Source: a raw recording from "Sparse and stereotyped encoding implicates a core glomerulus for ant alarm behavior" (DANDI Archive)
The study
The authors image the antennal lobe, the brain's first smell centre, in living clonal raider ants (Ooceraea biroi) during 5 s odour pulses. They ask how alarm pheromones are represented across glomeruli and how alike this is between individuals.

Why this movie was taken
It is one of many recordings, from the general odorant experiment, for comparison with alarm pheromones and paraffin oil controls; it was not chosen for its content. A 60-day-old worker (ie1-DsRed, ObirOrco-QF2, 15xQUAS-GCaMP6s) received 48% isopropanol from 2.3 to 7.3 s (archive: triggered at 3 s). GCaMP6s in olfactory sensory neuron axons brightens as calcium rises. Right lobe; up lateral, right anterior, though the picture may be rotated or mirrored. Two-photon, 40 volumes over 0-47.18 s, about 1.2 s apart; 0.385 µm pixels. Left: fluorescence, maximum projection of 8 of 33 planes (35-140 µm deep), dim planes brightened. Right: largest dF/F among these planes against the first two volumes, black 0% or less to white +150%; falls are not shown. Sideways movement was cancelled, but depth drift or tissue movement can cause speckle, patches or bright edges. Bleaching is uncorrected; projection hides depth and the skipped planes.

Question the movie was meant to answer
Does fluorescence in the antennal lobe change around the isopropanol pulse and, if so, where, when and for how long?

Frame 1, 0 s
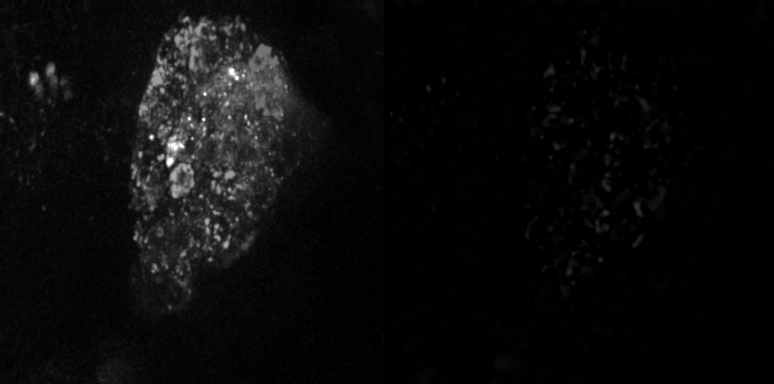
The antennal lobe is at rest before the odour, with no coherent glomerular response. Its labelled tissue is the axon endings of olfactory sensory neurons, whose cell bodies lie in the antenna. In insects generally, neurons with the same odorant receptor converge on one glomerulus, and clonal raider ants have about 500 glomeruli. When an odorant drives spikes down these axons, calcium enters the terminals and triggers transmitter release onto projection neurons and local interneurons; GCaMP6s reports that calcium with a lag.

The resting axons already fill the lobe with uneven fluorescence: compact bright clumps, a rounded glomerulus-like unit with a brighter rim, and a smoother patch toward the anterior-lateral side. This baseline mixes sensor expression, axon density and resting calcium, so a bright glomerulus is not necessarily an active one.

The dF/F map holds only faint, scattered flecks and short arcs. This volume is part of its own baseline, so near-zero values are expected, and the arcs probably come from slight tissue movement along structure edges, though small spontaneous calcium fluctuations cannot be excluded.

Isopropanol will test whether this general odorant recruits particular receptor-defined inputs. A convincing response would fill whole glomeruli and follow the pulse in time.

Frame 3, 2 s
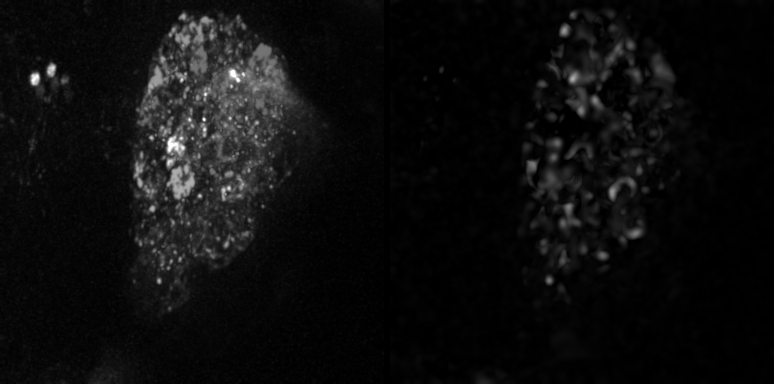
The lobe probably moves in depth around the opening of the odour pulse, and no isopropanol response can be separated from that movement. The movement seems to have begun before the odour: by 1 s, ahead of the pulse, the axon endings had already changed pattern almost as much as they change between 1 and 2 s. At 2 s the rounded glomerulus that had a brighter rim looks more filled and lobed, neighbouring clumps of axon endings change shape, and the medial end of the lobe thins. Calcium entry should brighten terminals without reshaping them.

The dF/F rise fits this, appearing abruptly across most of the lobe as crescents, partial rings and irregular patches, where receptor-specific input would be expected to fill discrete glomeruli. A crescent in the anterior-medial part looks like a glomerular border entering the sampled planes. This is also the first volume outside the baseline, so any shift now shows fully.

Muscle contraction or haemolymph pumping could move the brain; the early start argues against isopropanol itself as the trigger, though the switch of airflow could add to it. Some broader patches could still hide early calcium entry; persistence through the pulse would help, but only if the anatomy stays steady.

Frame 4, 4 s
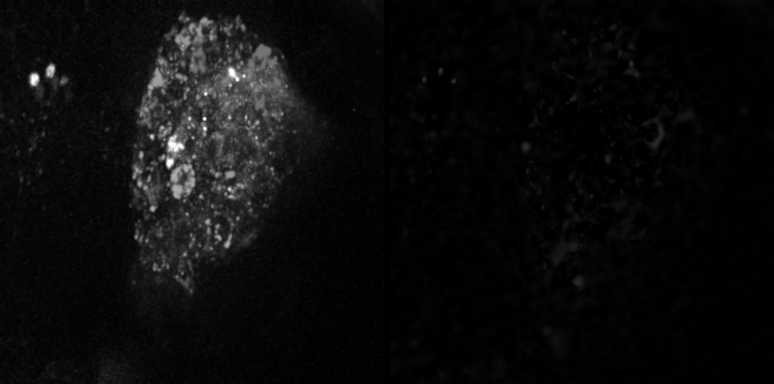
The lobe has probably settled back close to its resting depth, and the widespread dF/F rise has almost vanished while the isopropanol pulse should still be on. The rounded glomerulus has regained its bright rim and darker interior, as described at rest, while the crescents and patches have faded together. This strengthens the movement explanation: calcium entry driven by a continuing odour should persist, and GCaMP6s usually releases calcium too slowly for such a complete loss in about one or two volumes.

No glomerulus yet fills convincingly with signal. A weak partial ring near the anterior border and faint medial patches remain, but the ring follows an edge, as residual displacement would, and the patches are too dim to call a response. Sensory input may be absent, sparse, in unsampled planes, or still delayed by odour travel and sensor lag; a decrease in calcium would not appear on this map.

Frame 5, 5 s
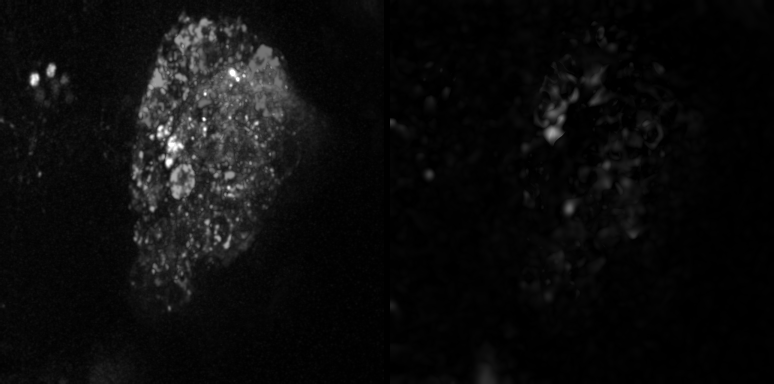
A small group of sensory axon terminals at the posterior edge of the lobe, lateral to the rounded glomerulus, brightens about midway through the pulse. This is the first local candidate for an isopropanol response. One compact patch shows the strongest dF/F rise, and bright clumps have appeared there in the fluorescence, beside ones that were already bright. If odorant receptors are driving these axons, calcium entering their terminals could produce such a restricted rise, delayed by odour travel and sensor lag.

Movement remains a strong alternative. The medial end of the lobe has filled out and changed outline, fine processes appear posterior to it, and dF/F also rises outside the lobe, so the sampled depth has probably shifted again. Curved bands beside the brightest patch, and the faint anterior ring, still follow edges. The rounded glomerulus keeps its rim, however, so this shift is probably milder or less uniform than at 2 s. Persistence of the posterior patch with steady anatomy would favour calcium.

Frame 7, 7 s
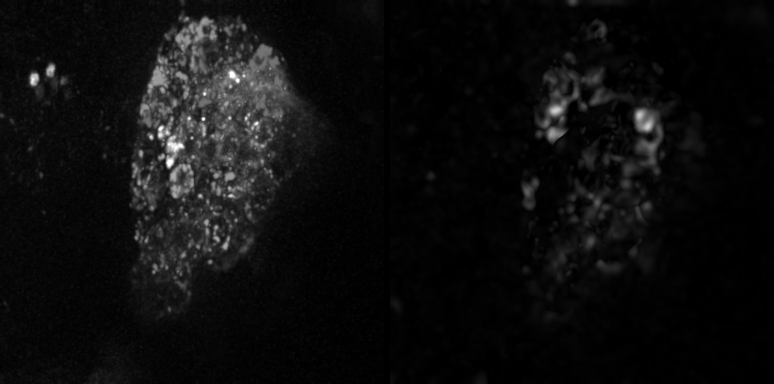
The sensory axons now give the most convincing sign of an isopropanol response so far, with localized input building late in the pulse. The posterior-edge terminals stay bright over successive volumes, and their strongest dF/F rise spreads laterally into an adjacent clump. On the opposite, anterior side, a compact patch that was barely raised at 5 s fills in at 6 s and strengthens by 7 s, while a weaker paired patch grows on the posterior edge, farther medially.

Calcium accumulating in the terminals of a few receptor types would explain this gradual, persistent rise, and different delays could reflect receptor sensitivity or depth. The rounded glomerulus keeps its rim and the lobe outline changes only modestly, unlike at 2 s, which favours calcium.

Slow depth drift is probably still contributing: the hook beside the anterior patch follows the ring noted earlier, and flecks spread through the medial lobe. A small spot near the rounded glomerulus, bright at 5 s, has already faded, so it was probably not sustained input.

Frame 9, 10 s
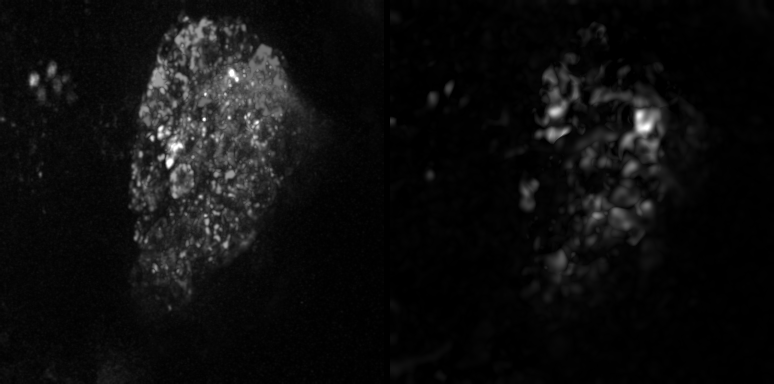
The sensory terminals of the anterior patch carry their strongest signal about 2.5 s after isopropanol should have ended, which fits calcium still accumulating or being held up by lingering odour, continued receptor firing and slow GCaMP6s decay. The patch becomes broader and about a third stronger by 10 s, and its fluorescence is roughly 70% above the start. The posterior-edge patches and the weaker medial pair hold roughly steady. In this kind of preparation, odour responses were scored at similarly late volumes (PMC11265976).

The lobe moves slightly in depth again, but toward the depth of the first volume. The labelled bodies posterior to the lobe return to their 0 s look, the brightest dimming as neighbours become clearer, and the fine pattern of axon endings matches 0 s better than in the preceding volumes. A lasting displacement from baseline therefore explains the patch poorly, although the coarser patchwork spreading through the anterior-medial lobe could still partly come from this shift.

Two compact central spots flare at 8 s. By 10 s the lateral one has lost most of its rise, while the medial one keeps about two thirds, so they do not behave as one unit. A return of the patch to baseline with steady anatomy would support calcium.

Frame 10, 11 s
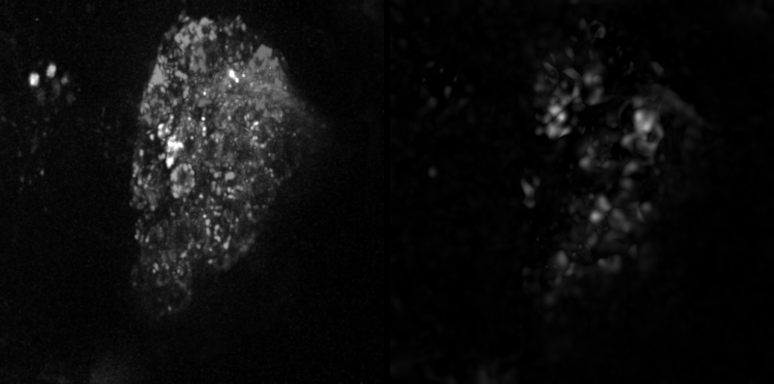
The sensory axon signal begins to fall about 4 s after the pulse, but the tissue moves again at the same time, so this is not yet a clean calcium recovery. The anterior patch dims clearly while keeping its place, and the weak medial pair on the posterior edge shrinks. Less receptor firing, calcium clearance from the terminals and slow GCaMP6s decay would produce such a decline.

Part of the decline probably reflects depth, because the labelled bodies posterior to the lobe return to two bright ones as their dF/F rise disappears, and the medial end of the lobe changes outline. The posterior-edge signal breaks into several small spots instead of fading as whole units, and a partial ring forms just medial to the anterior patch, both more like shifting borders than receptor-specific input. Two compact spots in the anterior-medial patchwork sharpen again, at the places that flared at 8 s and then weakened unequally; such flicker is hard to link to isopropanol. The anterior patch remains the best candidate.

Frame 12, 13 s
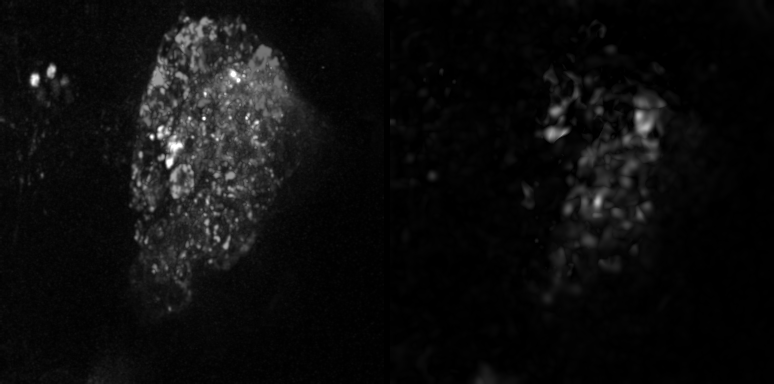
The sensory axon signal does not continue its fall as a clean recovery. Nearly 6 s after the pulse, the anterior patch is about as bright as at 11 s, so the decline noted then may have been partly a depth change. A single GCaMP6s decay should keep dimming, so a plateau means either that the terminals still receive input, from lingering odour or continued receptor firing, or that the tissue remains displaced from its baseline depth.

Displacement probably contributes. The hook medial to the patch breaks up by 13 s while a cap appears on its lateral side, and fine processes posterior to the lobe become clearer. The anterior-medial patchwork widens but rearranges from volume to volume, and the two spots that sharpened at 11 s do not last as a pair, unlike sustained receptor-specific input.

At the posterior edge, the signal narrows to two spots, the more medial one holding steady, while the weak medial pair keeps fading. These separate time courses could reflect different receptor inputs or uneven movement.

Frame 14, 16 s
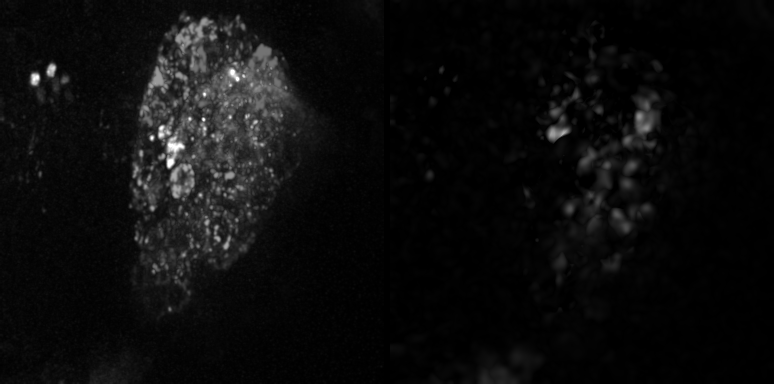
The terminals of the anterior patch resume their decline, dimming between 13 and 15 s, then holding about level at 16 s, almost 9 s after the pulse. Calcium clearance with waning receptor firing could produce this slow, stepwise fall, and the patch keeps its place while its lateral cap weakens. The weak medial pair on the posterior edge has nearly gone, which also fits recovery. By contrast, the more medial of the two posterior spots barely changes over these volumes; GCaMP6s decay alone should not hold a signal this long, so lasting input or a fixed offset in depth is more likely there.

The brain is probably still moving. A third posterior spot flares again at 15 s, as it did at 6, 8 and 11 s with dimmer volumes between, a flicker too quick for GCaMP6s. The brightest spot in the anterior-medial patchwork disappears by 16 s as rounder patches appear beside it, and dF/F grows in tissue medial to the lobe. Some of those rounder patches could be glomeruli, but their late, shifting appearance does not tie them to isopropanol.

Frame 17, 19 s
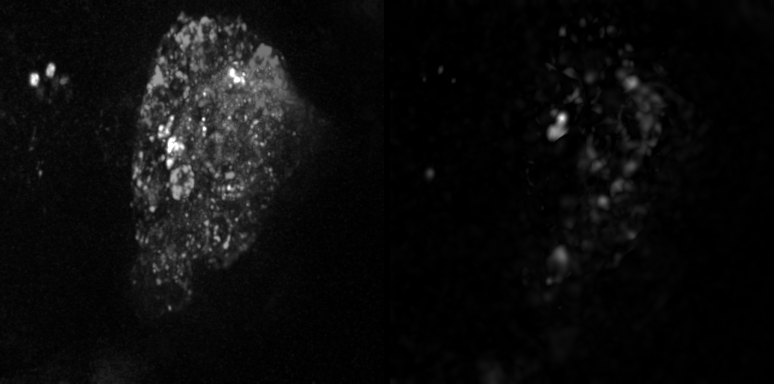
The anterior patch, the best isopropanol candidate, fades to about a fifth of its peak by 19 s, nearly 12 s after the pulse, as calcium clearing from its terminals would produce. Its fluorescence steps down steadily, from about 40% above the start at 17 s to 28% at 18 s and 18% at 19 s. The dF/F patch changes shape at 18 s, then breaks into faint pieces and fine arcs. That last break-up probably includes a small depth shift, because a recovering glomerulus should dim as a unit.

Other sites change in the same volume. The posterior signal, already raised, gains strength at the lateral spot that had been flickering, as the axon clumps there look more compact, while spots strengthen beside the bright anterior-lateral clump and appear toward the medial end. Fresh terminal calcium, spontaneous or driven by lingering odour, is possible, but simultaneous scattered gains and losses favour displacement. The rounded glomerulus and the labelled bodies posterior to the lobe look nearly unchanged, so any shift is small or uneven. The anterior-medial patchwork keeps rearranging and thins.

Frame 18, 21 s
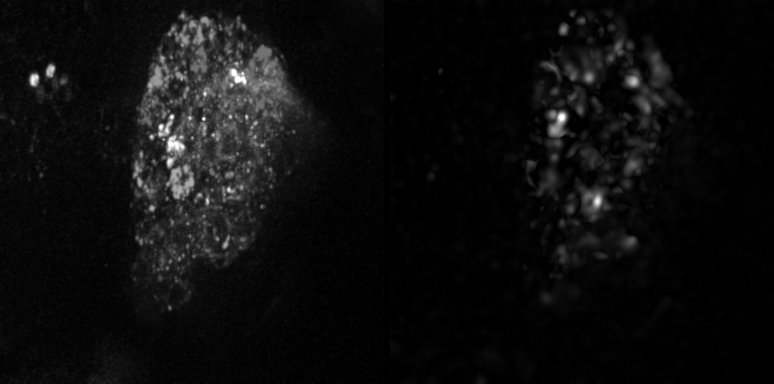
The antennal lobe probably shifts in depth again, much as it did at 2 s, and this time about 13 s after isopropanol ended. The rounded glomerulus loses its clear rim and looks filled and lobed, the medial end changes outline, and dF/F rises at once across much of the lobe as arcs, partial rings and small patches. A late burst of calcium in many axon types should not redraw the anatomy like this, so displacement explains most of it. The second occurrence, with no pulse running, also shows that such shifts need no odour; muscle contraction or haemolymph pumping remain possible causes. The site of the anterior patch does not brighten with this shift.

The posterior pair of spots keeps its shape, its lateral member brightening, and gains a weaker neighbour. Surviving a shift that alters so much else argues modestly for lasting terminal calcium there, though a structure long in depth could do the same. In the central-medial lobe, the place that was bright at 13 and 18 s flares again inside a broader halo. It could be a glomerulus filling, but its repeated, late flaring makes a link to isopropanol doubtful.

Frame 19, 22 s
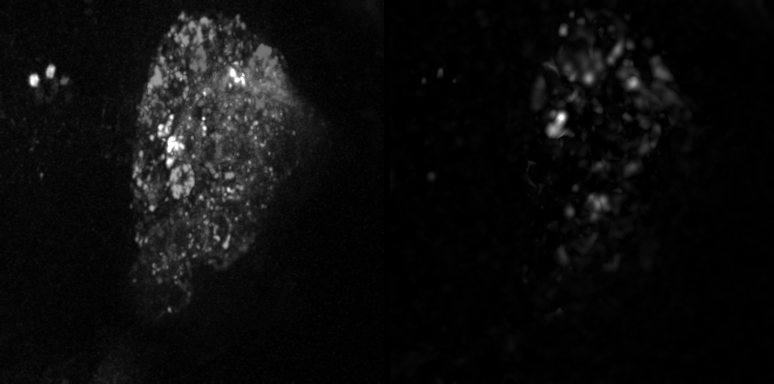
The lobe probably moves part of the way back toward its earlier depth within one volume, as it did after the 2 s shift. The rounded glomerulus regains a lobed rim around a darker centre, while the dF/F patch over it and the arc on its posterior border nearly vanish. Loss of signal together with restored anatomy supports displacement, and is quick for GCaMP6s decay.

The central-medial unit suggested at 21 s as a filling glomerulus now looks less likely to be one: its bright core has lost half its rise and the halo has broken into small patches, so a passing structure or a brief calcium event fits better than sustained input.

The return is uneven. Spots in the lateral lobe and beside the bright anterior-lateral clump persist, and an elongated patch appears on the posterior-lateral edge. The posterior pair stays bright through both the shift and its reversal, though its weaker neighbour dims. That modestly favours lasting terminal calcium there, but nearly 15 s after isopropanol it cannot be tied firmly to the odour.

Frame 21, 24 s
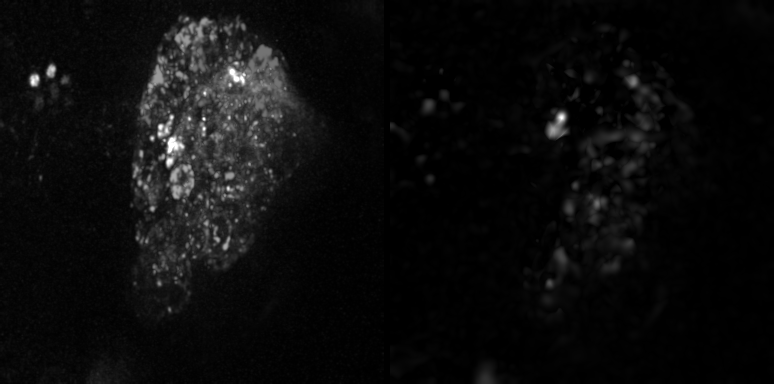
The lobe is probably still settling, and unevenly, so its lateral and medial halves change in opposite directions nearly 17 s after isopropanol. The lateral patches and the elongated posterior-lateral one dim together at 23 s and are almost gone by 24 s, while weak bands and patches spread through the centre and toward the medial end. A slight tilt or stretch in depth could produce this exchange. dF/F also rises outside the lobe, where dim labelled bodies appear beside the two bright posterior ones, so movement explains it better than lateral axons falling silent as medial ones fire.

The posterior pair keeps its shape and nearly its brightness while its surroundings rearrange. Lasting terminal calcium remains possible, but such constancy, without the decay expected after a brief pulse, fits a fixed offset from baseline depth at least as well. The spot beside the bright anterior-lateral clump also persists, but it appeared too late to tie to the odour. The central-medial unit briefly regains a core at 23 s, then breaks up again.

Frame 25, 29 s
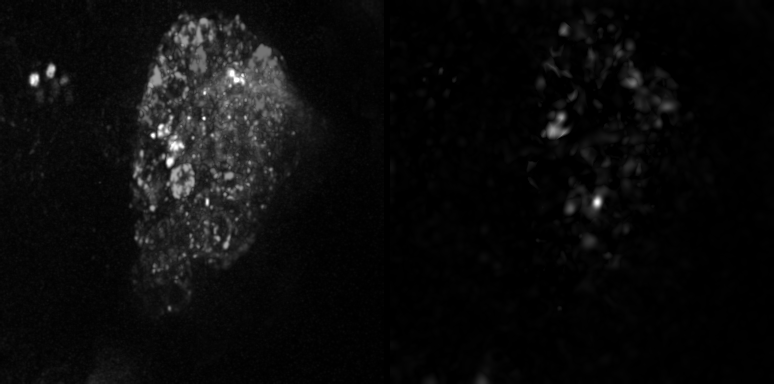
The sensory axons show no new odour-wide response about 20 s after isopropanol, but a small spot in the central-medial lobe brightens sharply at 28 s and holds at 29 s. It forms where the core appeared at 21 and 23 s, and a compact bright speck now appears in the fluorescence there, smaller than the whole unit. Repeated flaring at one place could be spontaneous calcium in a few terminals, or a bright bouton cluster drifting in and out of the sampled planes. Neither would be an isopropanol response filling a glomerulus.

The lateral spot of the posterior pair dims from 27 to 29 s while its medial partner changes little. Waning calcium could do this, but the neighbouring bright axon clump also dims and separates into smaller pieces, so uneven movement is likely involved. dF/F over the medial end largely fades, yet the pattern of axon endings across the lobe is no closer to the first volumes than it was at 24 s, so the lobe has not clearly returned to its baseline depth. The anterior-lateral patches still rearrange, so settling is incomplete.

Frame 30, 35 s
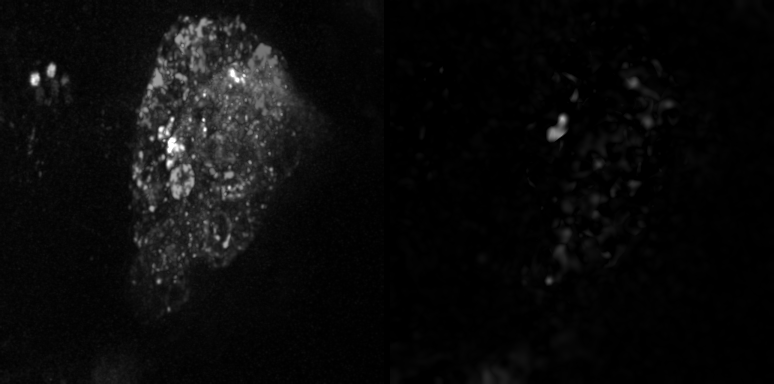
The lobe probably flickers between slightly different depths from one volume to the next, with no new isopropanol response up to 28 s after the pulse. The central-medial spot vanishes at 30 s, returns weaker from 31 to 34 s, then is gone again at 35 s. GCaMP6s rarely loses a bright signal so fast, so a bouton cluster slipping in and out of the sampled planes now fits better than spontaneous calcium.

The lateral spot of the posterior pair brightens at 30, 33 and 35 s and dims between, so its dimming up to 29 s was not lasting calcium decay. The neighbouring axon clumps merge and separate over the same volumes, as small movements, perhaps faster pumping sampled slowly, would produce. The pair's medial spot stays nearly constant, again more like a fixed offset than a fading odour response.

Elsewhere the scattered lateral dF/F thins after 30 s, leaving two weak anterior-lateral patches joined by a band, so the lobe lies closer to baseline; bleaching may contribute.

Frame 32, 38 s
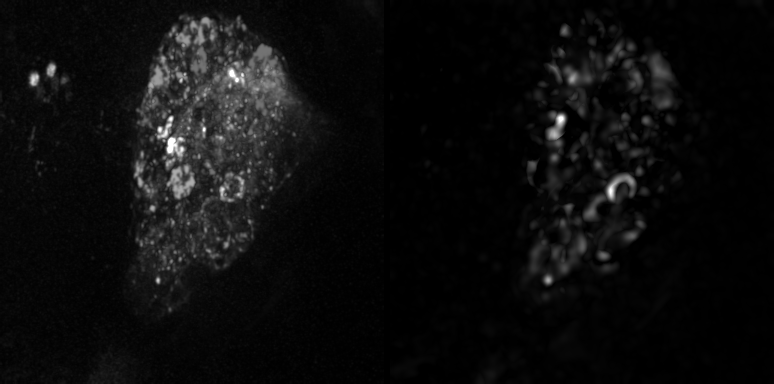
The antennal lobe probably shifts in depth a third time, about 30 s after isopropanol, beginning in its anterior-medial part at 36 s and involving most of the lobe by 38 s. A ring of axon endings with a dark centre replaces a row of clumps there, and the strongest new dF/F is a crescent along that ring's lateral and posterior border. Calcium filling a glomerulus's terminals should brighten the unit without redrawing it, so a rimmed glomerulus has probably entered the sampled planes, as suggested for the crescent at 2 s. The oval rim medial to it widens, and the rounded glomerulus looks more filled and lobed, as in the earlier shifts.

The smooth anterior-lateral patch also rises broadly; calcium there is possible, but its rise coincides with the movement. The posterior pair persists, its lateral spot brightening again, which fits neither a decaying odour response nor a sensor slowly clearing calcium.

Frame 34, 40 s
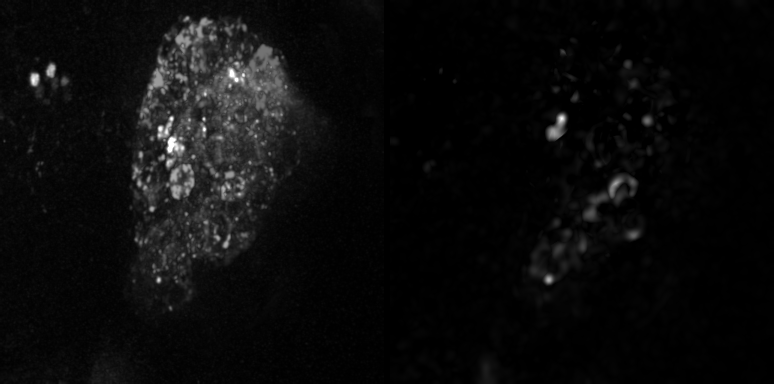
The antennal lobe probably ends its third depth excursion by 40 s, returning quickly laterally but incompletely in its anterior-medial part. The excursion still holds at 39 s, when extra patches line up between the posterior pair and the rounded glomerulus. One volume later nearly all of these, and most of the lateral arcs, are gone, and the rounded glomerulus again shows a lobed rim around a darker centre. Such a joint loss with restored anatomy is too fast for GCaMP6s decay across many axon types. The smooth anterior-lateral patch loses its rise too, which weakens the calcium reading left open at 38 s.

The anterior-medial ring of axon endings breaks back into clumps, yet its crescent persists, dimmer, beside weak patches and a compact spot near the medial end, so that region probably remains displaced. The posterior pair outlasts this shift as well. About 33 s after isopropanol, a fixed offset or local change in the terminals explains it better than lingering odour.

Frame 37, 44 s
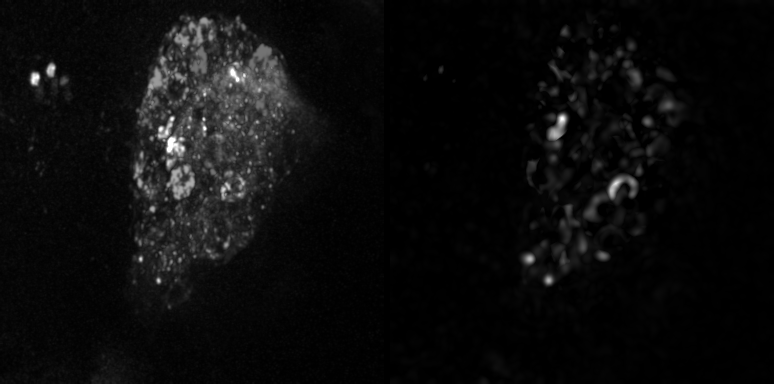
The antennal lobe is probably still swinging between depths, and by 44 s, almost 37 s after isopropanol, it enters a fourth excursion resembling that at 38 s. The anterior-medial crescent almost vanishes at 41 s, returns weakly at 42 s and is strong at 44 s, as the axon endings beneath it again form a ring around a dark centre. GCaMP6s should not lose and regain a bright signal so quickly, so a glomerular border slipping in and out of the sampled planes fits better. The labelled bodies posterior to the lobe support this, dimming at 41 s while neighbours become clearer, then recovering.

At 44 s, arcs and patches spread across most of the lobe together, unlike receptor-specific input. The posterior pair persists, its lateral spot dimming and brightening with these shifts. A compact spot appears on the posterior-medial edge at 42 s and holds; terminal calcium is possible, but too late to tie to the odour.

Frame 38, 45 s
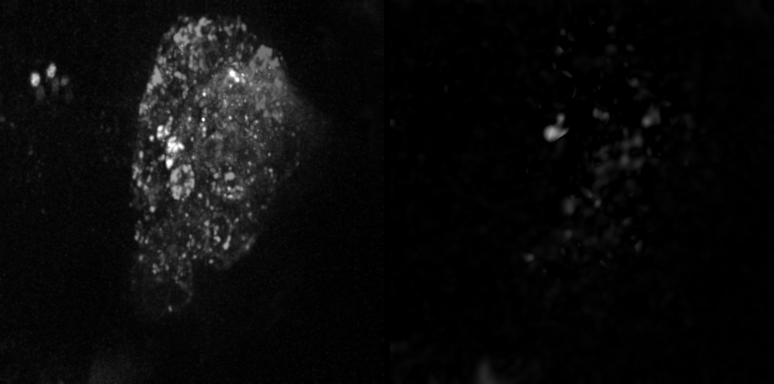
The antennal lobe probably ends its fourth depth excursion within a single volume, about 38 s after isopropanol. The anterior-medial crescent and most of the scattered arcs and patches vanish together, as the ring of axon endings beneath the crescent breaks back into clumps and the rounded glomerulus shows a clear rim around a darker interior. GCaMP6s decay should neither act so fast across so many axon types nor redraw the anatomy.

The return is incomplete: a faint outline shows at the medial end, dF/F rises in tissue beyond it, and weak patches persist through the central and anterior lobe. The posterior-medial edge spot that held at 42–44 s also fades, making sustained terminal calcium there less likely. In the posterior pair, the lateral spot falls sharply while its medial partner stays the strongest signal in the lobe, as a fixed offset or lasting local calcium could produce; neither can be tied to the odour.

